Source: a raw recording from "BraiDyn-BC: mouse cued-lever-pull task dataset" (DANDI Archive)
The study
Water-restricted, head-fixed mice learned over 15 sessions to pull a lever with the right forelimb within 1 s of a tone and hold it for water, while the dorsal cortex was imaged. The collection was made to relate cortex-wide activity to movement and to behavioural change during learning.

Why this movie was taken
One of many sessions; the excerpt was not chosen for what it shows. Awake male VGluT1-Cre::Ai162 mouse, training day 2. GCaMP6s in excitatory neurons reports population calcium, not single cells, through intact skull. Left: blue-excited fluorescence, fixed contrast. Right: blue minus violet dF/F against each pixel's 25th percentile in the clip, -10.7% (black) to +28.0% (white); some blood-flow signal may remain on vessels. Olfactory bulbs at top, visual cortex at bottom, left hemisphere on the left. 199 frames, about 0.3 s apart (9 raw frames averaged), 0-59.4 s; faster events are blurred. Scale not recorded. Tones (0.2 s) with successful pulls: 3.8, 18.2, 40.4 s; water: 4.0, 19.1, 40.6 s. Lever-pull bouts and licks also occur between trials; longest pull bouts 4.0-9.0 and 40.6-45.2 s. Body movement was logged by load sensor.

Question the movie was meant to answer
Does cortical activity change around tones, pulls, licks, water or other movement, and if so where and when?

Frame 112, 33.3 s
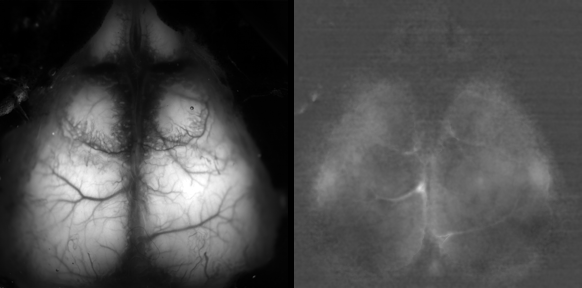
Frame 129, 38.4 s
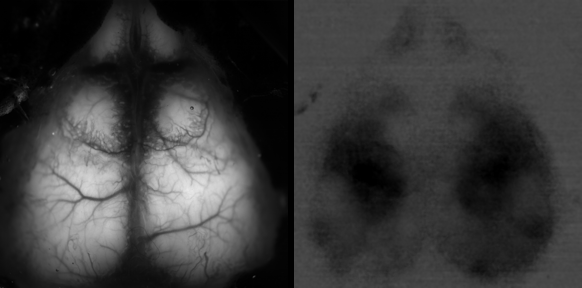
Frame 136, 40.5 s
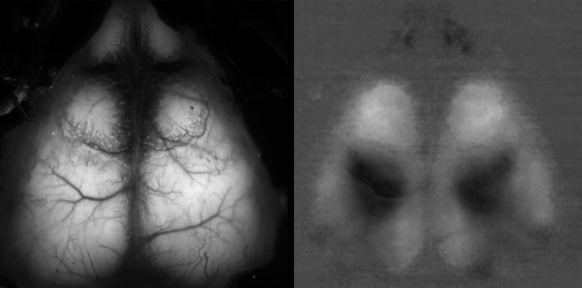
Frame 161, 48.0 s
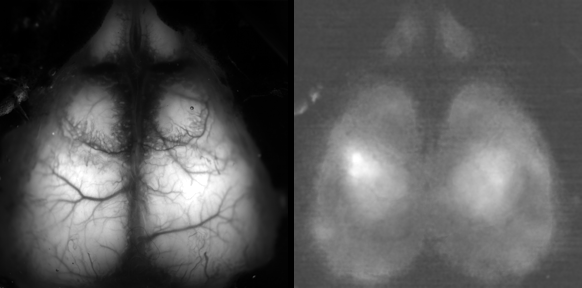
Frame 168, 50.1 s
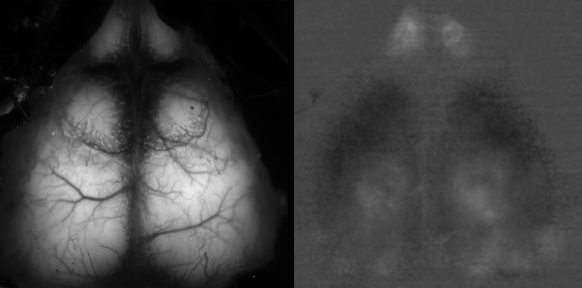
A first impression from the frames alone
Frontal cortex stays active for over a second in a nearly still mouse while central somatosensory fields are silenced. Seen: from 39.3 s both frontal areas jump well above reference and stay there until the 40.4 s tone. The central fields remain deeply below reference behind a sharp shared border (clearest at 40.5 s). Logs show one lick at 38.9 s, no pull until 40.6 s and a low load-sensor reading. Other restarts show a frontal lead of only about 0.24 s, so this one separates frontal drive from limb feedback unusually well. Known: frontal preparatory activity without movement occurs in trained mice. Inference: on day 2, before the tone means much, this could be internal preparation, withheld movement, the aftermath of a lick or rising arousal. The sinus does not flare here, so vigorous movement is unlikely.

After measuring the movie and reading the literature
Frontal cortex switches on before the go tone
Once in this minute, for about a second before a go tone and with no lever pull logged, the front of the mouse's brain was active while its body-touch areas sat at their usual resting low; the same animal showed similar, mostly shorter, splits in two later sessions, and whether this is preparation or small face or paw movements could not be tested.

What could not be tested comes first: whether the mouse was still. Face, body and eye videos, 30 Hz load, pupil, the original violet channel and control mice were not available, so the cause is inference.

What is seen: once in this minute, before 1 of 3 tones, both frontal areas jump in one frame from -0.6 to about 11% and stay near 10% for 1.1 s until the tone, while central fields stay near -9% and rise only after the pull starts. The lead of 1.5 s compares with -0.06 to 0.55 s at eleven other restarts.

Could processing have made it? The split is present in raw blue, and a 0.1 px shift changes the regions by under 0.2%. But much of the central depth comes from subtracting violet: raw blue is only about 1% below reference. Averaging nine frames blurs events below 0.3 s and could merge brief bursts into apparent sustained activity. The excerpt is one minute of thirty, so frequency is unknown. 'Silenced' should read 'at the usual between-bout trough', although it lasts longer than usual.

'Nearly still' is unsupported. The load reading is a 2 s mean, a lick came at 38.9 s, and a lateral, probably orofacial, strip is active. The sinus is also quiet during real pulls. The image step at onset is ambiguous.

Repeats: one common rule finds 6 split frames here, 16 and 12 in the same mouse on days 5 and 8, and 1, 0, 0 in three other mice. A run of over 1 s appears in 1 of 5 other movies, and in none using raw blue. The claim is limited to one mouse.

Evidence against preparation: two of three tones here lacked it, and one of those was answered just as fast. On day 8 the split before tones was weaker than at matched quiet times; clustering before pulls beat chance in 1 of 3 sessions. Frontal level did not predict response speed over 14 tones; central quiet did, post hoc.

Best reading: a waiting-period frontal and orofacial state, quite possibly with small face or paw movements. The source paper does not describe it; Fig. 7 may contain an averaged version. The nearest opened work, PMC9671502, shows motor and limb cortex changes seconds before self-paced lever pulls; PMC8285666 shows frontal delay activity mixed with anticipatory movement. What remains new is small: a single-trial map on training day 2, with a lead about three times longer than the next in the clip.

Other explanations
1. Covert orofacial or paw movement (about 50%, overlapping the best explanation). For: lick contact at 38.9 s; lateral strip in the onset map; the source paper says nose and forepaws start before pulls. A 0.10 px image step, the largest of the clip, coincides with onset, but image shift follows F-C in two later sessions (r 0.70, 0.71; 0.21 here) so it may be registration bias. Against: load 0.1 (a 2 s mean, blind to small movements); no further lick. The quiet sinus is no evidence of stillness: it was also quiet at most pulls, including 40.6 s.
2. Aftermath of the lick (10%): frontal holds for 1.2 s although it can fall 4.5-5% per frame elsewhere. Raw blue frontal does sag from about 11 to 7-8% by 39.9 s, which partly favours this rival.
3. Arousal (10%): olfactory bulb and visual ROIs stay at or below reference to 40.2 s; pupil unseen.
4. Blood-flow or correction artefact as the whole split: under 5%. As part of the central depth and of the apparent duration in other sessions: about 80%.
5. Motion artefact: under 2%.
6. Active inhibition of central cortex: 10%; no deeper than ordinary pauses, only longer.

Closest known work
Nearest: PMC9671502 (Mitelut 2022, opened, passages read): self-initiated water-rewarded lever pulls under widefield calcium imaging; stereotyped activity seconds before pulls in motor and limb cortex, and fewer body movements before pulls. Differs: averages and decoding; motor cortex inhibited from about 5 s before rewarded pulls, activated about 2 s before random left-limb movement; no sustained frontal-on/limb-off map in the passages read. Left as new: only that single-trial map and its length on day 2.
PMC8285666 (Esmaeili 2021, opened, passages read): focal frontal delay activity remains after anticipatory movement is accounted for; orofacial cortex transiently suppressed. Differs: trained whisker-cued licking; orofacial rather than limb/trunk decrease.
PMC10120783 (opened, passages read): anterior M2 increase tied to spontaneous locomotion. Differs: locomotion.
PMC13738511 / PMC13746218 (opened, abstract only): phase of a resting cortex-wide mode at cue arrival predicts pulling; may include this state, not checked.
PMC12307678: source, see above.

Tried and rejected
Image shift as proof of movement: rejected; it follows the split itself in later sessions and not the load sensor (r 0.23, 0.04, -0.01). Sinus as a movement gauge: rejected. Frontal level as predictor of latency: not supported. Tone anticipation as a general rule: not supported, day 8 goes the other way. Whole-split haemodynamic origin: rejected. Growth with training and 'every run is followed by a pull': withdrawn; the earlier run counts (1, 4 and 5) used session-specific thresholds, and pulls are frequent enough that only 1 of 3 sessions beats a circular-shift null. Generality across mice: not supported, 0 of 3 beyond one frame. Two further literature searches gave no closer match.

